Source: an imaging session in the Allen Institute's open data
# Cells that fire between pictures, and cells switched by the eye, in mouse visual cortex

A mouse watches a familiar picture flash on and off. One might expect its visual cortex to answer each flash with the same cells and then fall quiet. The patch of cortex described here did neither. Of the cells with a stable preference for one picture, about four in ten fired mainly after that picture had gone, and the next flash largely shut them off. Among the cells that answered the picture itself, a small movement of the eye could silence one and start another.

The mouse held a surprise too. Its score suggests it had given up on its task, but it was often responding correctly and slightly too late. It licked for a new picture but not for the old one shifted by its own eye movements, although the two left this patch of cortex about equally active.

## The circuit and the experiment

Excitatory cells in layer 2/3 of primary visual cortex combine input from layer 4 and the thalamus with input from their neighbours and from other areas. Each sees a small part of the visual field, is held in check by local inhibition, and helps relay the result to higher visual areas.

This session followed 516 such cells, 175 µm deep in a field of about 350 by 400 µm, in one 110-day-old female mouse. The cells made the slow calcium indicator GCaMP6s, which brightens after spikes. "Activity" below means the summed size of these calcium events. It reflects bursts better than single spikes, and group averages are dominated by the most active cells.

For an hour, one of eight natural pictures flashed for 250 ms at a time, with 500 ms of grey between flashes. After several repeats the picture changed, and a lick within about 0.75 s earned water. The mouse had seen these pictures in 19 earlier sessions. On this day, for the first time in its experience, some flashes were omitted, 201 in all. Five minutes of grey came before and after the task, and ten showings of a 30-second film ended the session. The mouse ran for 86% of the task and mostly sat still afterwards.

All measurements come from this one session. Other work is cited by name, and the mechanisms are proposals.

## 1. Familiar pictures add little to total activity

While the mouse ran, the population was about as active in front of a blank grey screen as during the task, with an uncertainty of about 20%. When the mouse sat still, activity in the task was only half that on the final grey screen. The pictures changed which cells were active: only 7 of the 15 busiest cells in the task were among the 15 busiest on grey. During running, the summed activity of the 296 cells with no detectable picture preference fell to about half its grey-screen level, but some ten cells accounted for nearly all of that fall.

Just 15 cells, 3% of the population, supplied half of all task activity, and activity on grey was just as concentrated. The median cell produced about one detectable event a minute. A typical event raised fluorescence by 22%, and large isolated events faded by half in about 0.8 s. A typical repeated flash drew events from three of the 516 cells.

Many of the quiet cells were able to respond. During the film those 296 cells were about ten times as active as in the task, although their activity had already tripled on the grey screen in between, and 104 of them followed the film reproducibly. With the mouse sitting still, the film drove the whole population 2.2 times as strongly as grey did, or 1.7 times if bouts of licking are left out. Supplying half the activity now took 52 cells, against 10 to 20 in equally long stretches of the task. The film came last and at a different level of arousal, so its content may not be the only cause.

Familiar pictures are known to evoke weaker, more selective responses than new ones in this task (Garrett and colleagues, 2020, eLife). The total may stay low because each picture excites a few well-matched cells and recruits inhibition that quietens some of those most active on grey.

## 2. Each picture has one set of cells for its presence and another for its aftermath

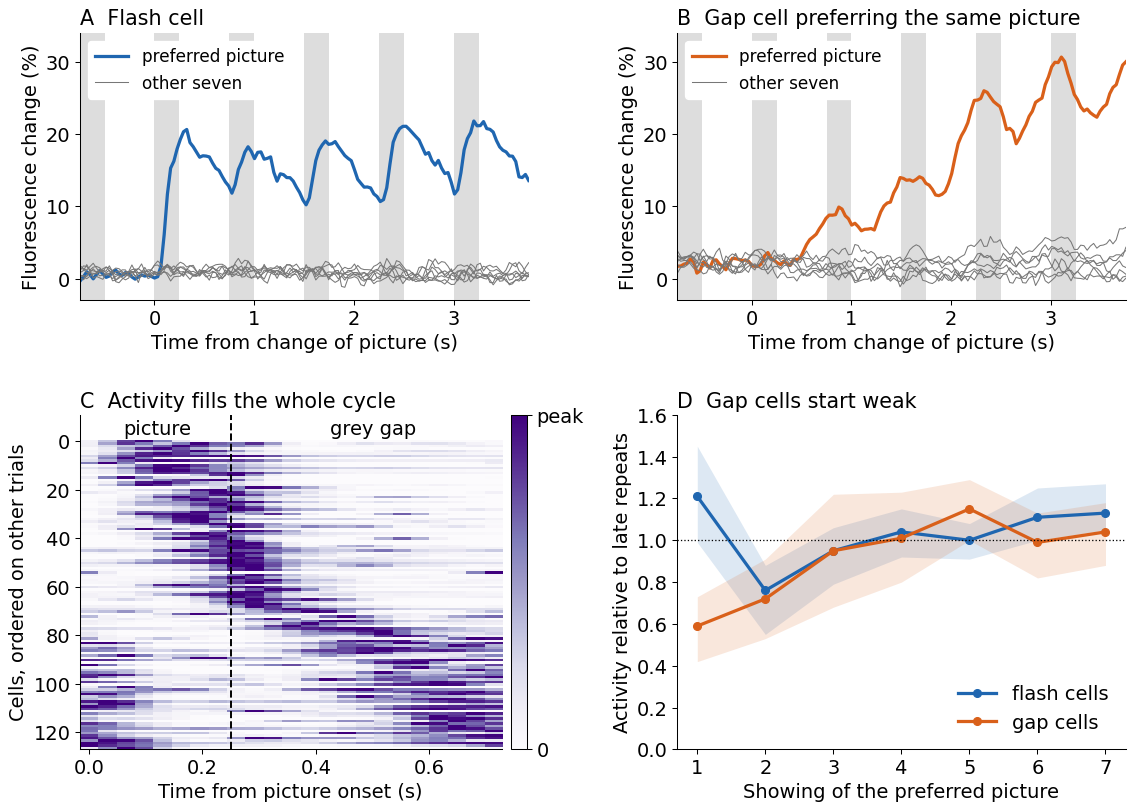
Activity depended on the picture in 220 cells. Of these, 127 kept the same favourite in two independent halves of the trials. Their peaks spanned the whole flash cycle and can be divided into two broad groups (panels A to C; grey bars mark flashes).

Seventy-two "flash cells" peaked during or just after the picture, at a median of about 230 ms from its onset. They were very selective. In 67 of them the second-best picture drew less than half the response of the best. Few were dependable, however: only seven gave a detectable event on more than half the showings of their favourite.

Fifty-five "gap cells" peaked in the grey interval, at a median of about 610 ms, some 360 ms after the picture had vanished. The screen was then identical whatever had come before. Yet on trials not used to pick them, gap cells were 4.8 times as active after their favourite as after other pictures, and about four times as active as on the long grey screen before the task. Their activity in a single gap identified the preceding picture 45% of the time, where chance is 12.5%, though the lingering signal of the flash cells did about as well. All eight pictures had cells of both kinds.

A slow indicator can make old activity linger, but a fading signal does not grow brighter. Fluorescence rose across the gap in 44 of the 55 gap cells and in only 2 of the 72 flash cells, while the surrounding mesh of axons and dendrites dimmed on average. Forty-eight gap cells stayed selective after allowing for running, pupil size, eye position, brain movement and time in the session.

The cells were intermingled. Pairs within 25 µm shared a favourite 13% of the time, against 14% by chance, and neither group clustered. Shared flash-to-flash fluctuation was weak and declined with distance, from a correlation of 0.08 at about 20 µm to 0.04 beyond 200 µm. Much of it may be stray light, since removing the surrounding glow left only 0.03 and 0.02.

One plausible source of gap activity is a negative afterimage. Primate retinal ganglion cells rebound when a prolonged coloured stimulus ends (Zaidi, 2012, Journal of Ophthalmic and Vision Research). A similar rebound after these brief flashes would make grey look like a faint negative of the picture, which would suit a different set of cortical cells. Rebound from inhibition within cortex could produce the same result.

## 3. An omitted flash lets some gap cells carry on

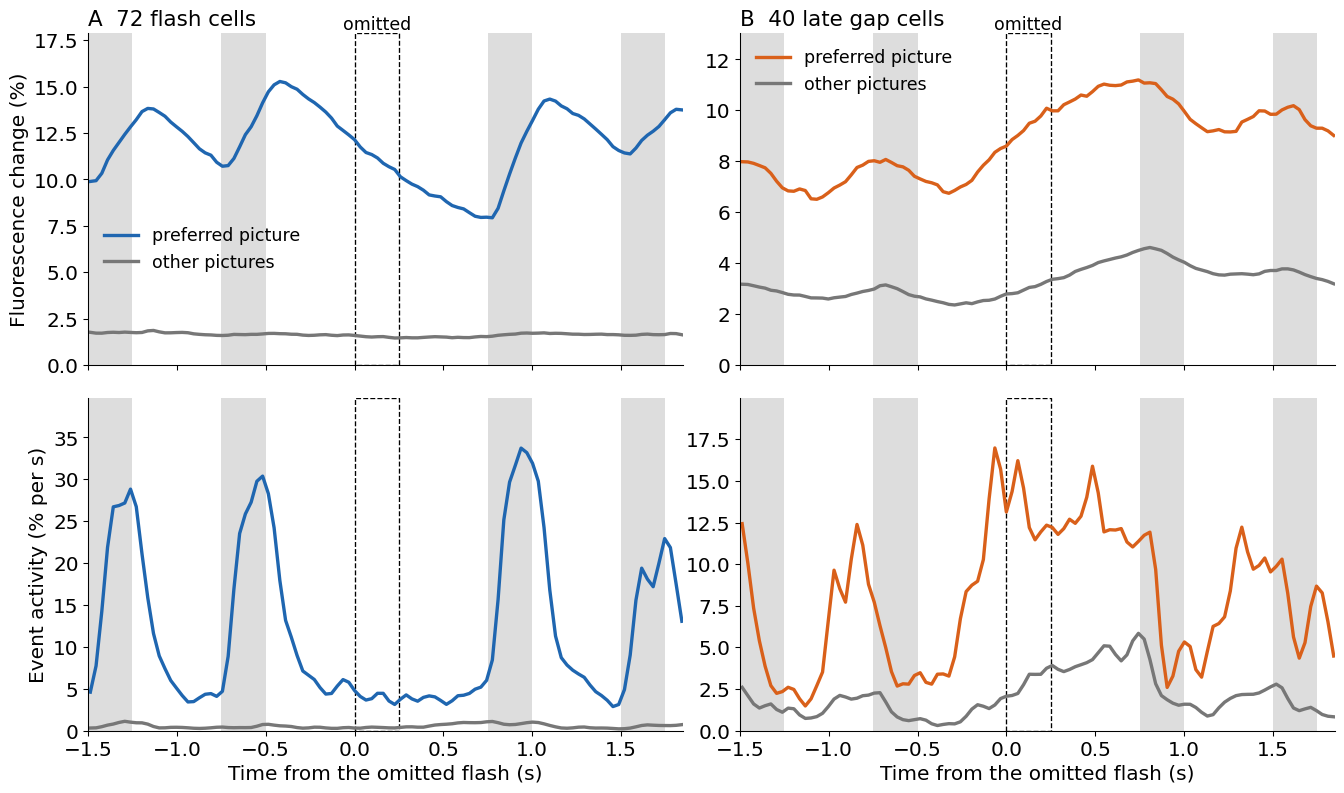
Omissions stretched the grey interval to 1.25 s. Flash cells did not fill in the missing picture, and their fluorescence kept falling (A). The 15 earliest gap cells also faded.

As a group, the 40 later gap cells kept going (B). An ordinary flash cut their activity to 28% of its level just beforehand, and a different picture cut it to 23%. With no flash, between two thirds and all of it remained more than a second after the last picture had gone, depending on how the slow signal is read. They also remained selective, with about 2.5 times as much activity after their favourite as after other pictures (95% interval 1.6 to 3.7). A few cells carried this effect. Five supplied about 60% of the late activity, and more than a third gave no detectable event that late after their favourite.

There was little sign of a timed alarm. No single cell showed a reliable jump in the first 0.3 s after the flash was due, and only 12 rose reliably later. Population activity drifted up to 1.6 times its level in the preceding gap, mostly through a handful of cells. This rise did not shrink over the hour, as fading surprise would have predicted.

Part of the rise was unrelated to picture preference. After non-preferred pictures, late gap cells doubled or tripled their low activity, which brought them back to about their level on a long grey screen. When the flashes stopped for good, population activity over the next 30 s was about 2.6 times that of the preceding minute. On that single occasion, which coincided with an eye movement, none of the five most active gap cells preferred the last picture shown.

Gap activity therefore seems to have two ingredients: a trace of the last picture, and a general release from the suppression that flashes impose. VIP interneurons, which inhibit other inhibitory cells, ramp up between familiar pictures and through omissions in this task (Garrett and colleagues, 2020). They could supply the release. That study found such ramps rare in excitatory cells. Here late gap cells made up only 8% of all cells, but nearly a third of those with a stable preference.

## 4. A change briefly recruits extra cells, while gap cells start weak

A changed picture evoked 1.8 times the population activity of the flash before it. The steady flash cells contributed less than might be expected. Their first response was only about 1.2 times their response to late repeats, and after a dip on the second showing they recovered (first figure, D).

Between half and three quarters of the extra activity came from other cells, depending on how strictly events were counted. Cells that answered a change without being steady responders to that picture fired about three times as strongly on its first showing as on late repeats. Nearly all of that advantage had gone by the second showing. The surrounding axons and dendrites brightened four times as much for a change as for a repeat.

Gap cells did the reverse. After the first showing of their favourite they reached only 59% of their eventual activity, and they needed about three showings to approach it, though the indicator may exaggerate such a build-up. The deficit remained when the mouse kept running and when it did not lick. Some of it was a general lull after any change, since their activity after non-preferred pictures also dropped, to 73%. One flash of a new picture removed about 84% of the old picture's gap signal.

Hu and colleagues (2021, PLoS Computational Biology) argued that synapses weakened by repetition supply the memory for this task, with no need for sustained firing. The briefly recruited cells fit that account, as fresh input would lift them over threshold just once. The gap cells show that some picture-specific firing also bridges the interval. Whether the mouse uses it is unknown.

## 5. Eye position changes which cells answer a picture

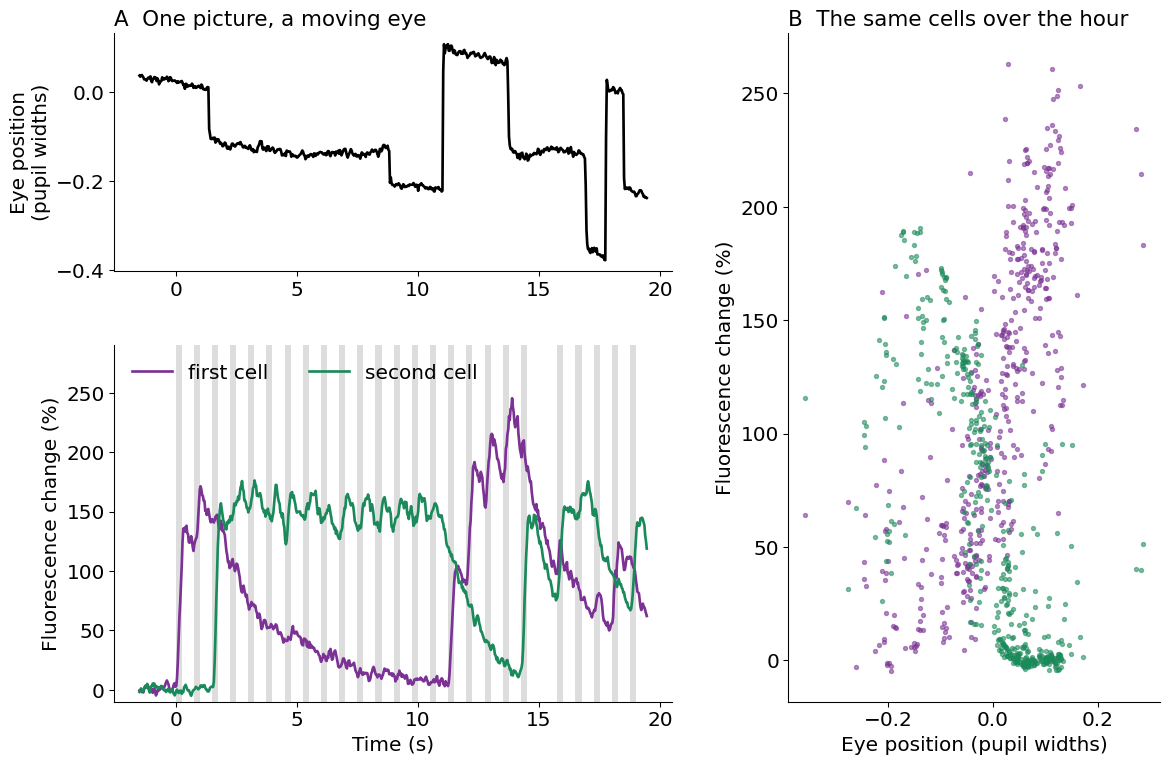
During the task the mouse made about eight quick sideways eye movements, or saccades, a minute. A typical one moved the pupil by a fifth of its width. Saccades in head-fixed mice average about 7 degrees (King and colleagues, 2023, eNeuro).

These small shifts could have large effects. The two cells in the figure, among the clearest cases, lay about 120 µm apart and preferred the same picture. Between eye positions a quarter of a pupil width apart, the first cell's fluorescence signal rose from 48% to 178% above baseline, while the second's fell from 129% to 9%. As the eye moved back and forth they took turns, although the picture stayed the same.

Eye position influenced 48 of the 72 flash cells beyond any effect of running, pupil size, sideways brain movement or elapsed time. Twenty-four favoured one direction and 24 the other, which argues against a common rise in arousal. In the 19 strongest flash cells, eye position predicted a median 28% of the variation in response to the favourite picture, and up to 74%. Running and pupil size together predicted none in the median cell. Across all flash cells, most of which fired rarely, eye position typically predicted a few per cent at most, and one very strong cell was indifferent to it.

The switch took a single flash. In the sensitive cells, a saccade towards the favoured position raised the next response about sixfold, and a saccade away roughly halved it. Eye position also influenced 25 of the 55 gap cells, as would be expected if their trace is tied to a place on the retina.

The simplest mechanism is that a saccade slides an edge or patch of texture into one cell's receptive field and out of another's. A cell's "favourite picture" is then really a favourite fragment, seen from a particular angle. Part of what looks like unreliable firing in this cortex is probably a faithful response to a shifted retinal image.

## 6. Half of the misses were late answers

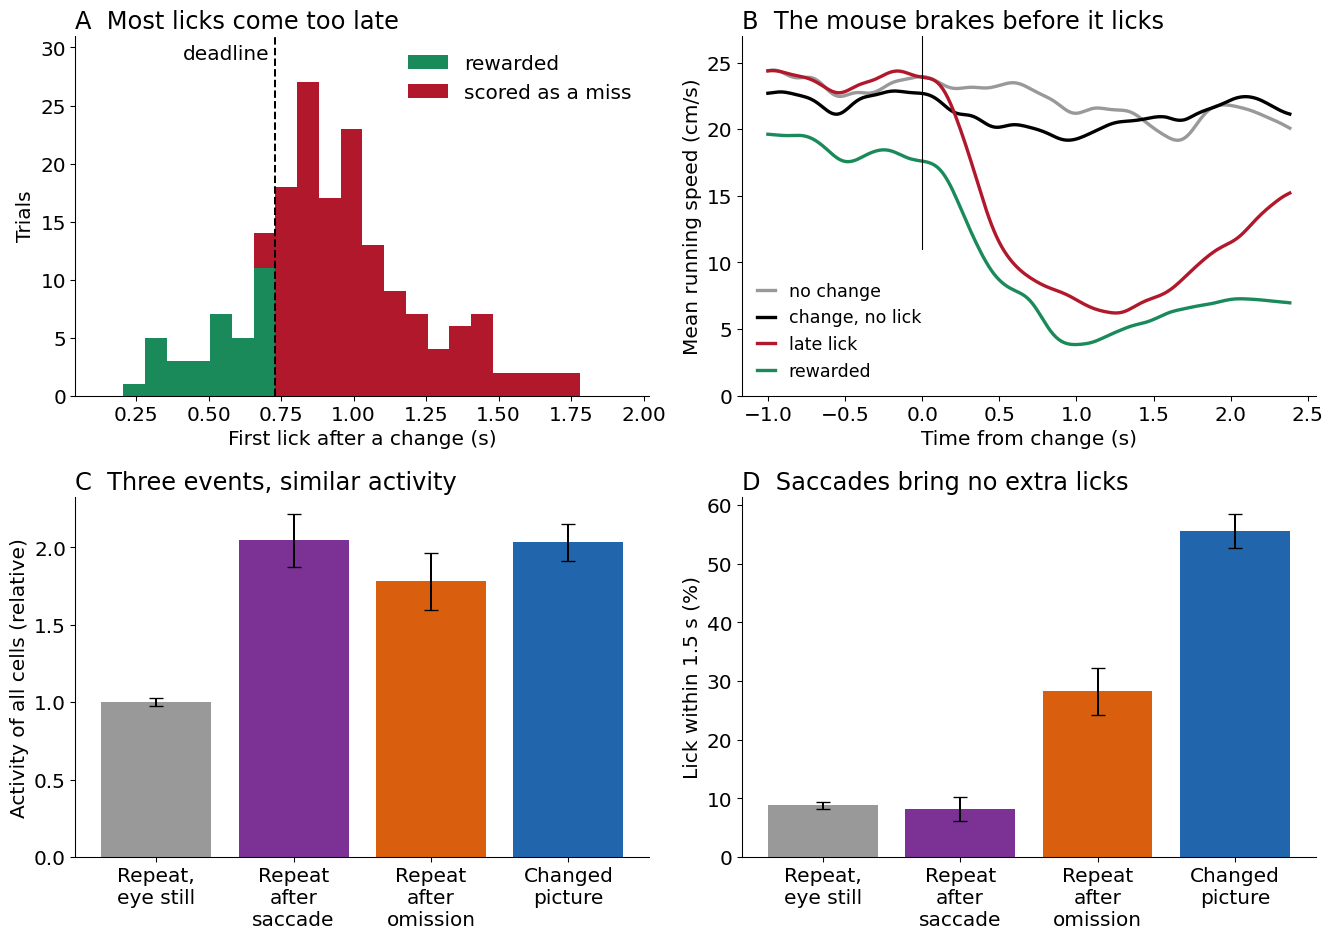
The mouse earned water on only 35 of 304 changes, or 12%. That is barely above its 9% rate of licking on test trials with no change. But on 134 of the 269 misses it licked after the deadline and within 1.5 s (A). Counting these, it answered 56% of changes, against 16% of no-change trials. Its median delay was 0.90 s.

Its legs responded much sooner. Braking began about a quarter of a second after the change, and on late-lick trials speed had fallen from about 24 to 9 cm/s by the deadline (B). Even when it did not lick, it braked by more than 10 cm/s after 22% of changes, against 6% of comparable repeats, so it probably noticed some of those changes too. A reasonable guess is that this persistent runner slowed down before licking, and that the sequence took too long.

The cortex registered changes either way. Activity rose 1.9-fold on changes followed by a lick and 1.4-fold on the others. The pictures themselves differed greatly, drawing licks on anywhere from 13% to 86% of their appearances as the new picture. For a given picture, response size was only weakly related to licking (correlation 0.12). Most of the variation in the decision probably arose outside this small patch.

## 7. A saccade leaves the circuit as active as a change does, but brings no extra licks

If the mouse simply licked whenever visual cortex became more active, its own eye movements should mislead it. Activity during the first repeat after a saccade was about twice that during a repeat seen with a steady eye, and a real change reached the same level (last figure, C). The match held at similar running speeds. The rise around a saccade was less abrupt, however, as activity was already 1.6 times the steady level one flash earlier.

The mouse licked after only 8% of those post-saccade flashes, compared with 9% of steady-eye repeats and 56% of changes (D). It also tended to speed up after a saccade, whereas it braked after a change. Omissions did partly fool it: the repeat that followed one raised activity 1.8-fold and drew a lick 28% of the time. Similar totals thus went with very different behaviour, so total activity in this patch cannot by itself be the instruction to lick.

The surge after a saccade probably has two sources. The shifted picture falls on inputs that have not adapted to it. Saccades were also followed by a surge with no picture present, nearly tripling activity on the grey screen before the task. King and colleagues (2023) likewise found saccade responses on grey screens and argued that they are largely not visual. Because saccades here tended to accompany acceleration, signals from the eyes and from the body cannot be fully separated.

Such a movement signal could tell later areas to discount the surge. Alternatively, those areas may recognise the picture in a way that tolerates small shifts, whatever causes them. This session cannot choose between the two.

## What this patch of cortex passes on

For a well-known picture, these cells send a sparse message that depends on timing and viewpoint. A few answer the picture now on the screen, often only from certain eye positions. Others reflect what was there half a second ago, until the next flash interrupts them. A wider group joins briefly when the picture changes or the eye moves. The mouse licks for a new picture and not for a shifted one, so it must rely on something more than the overall amount of activity seen here.

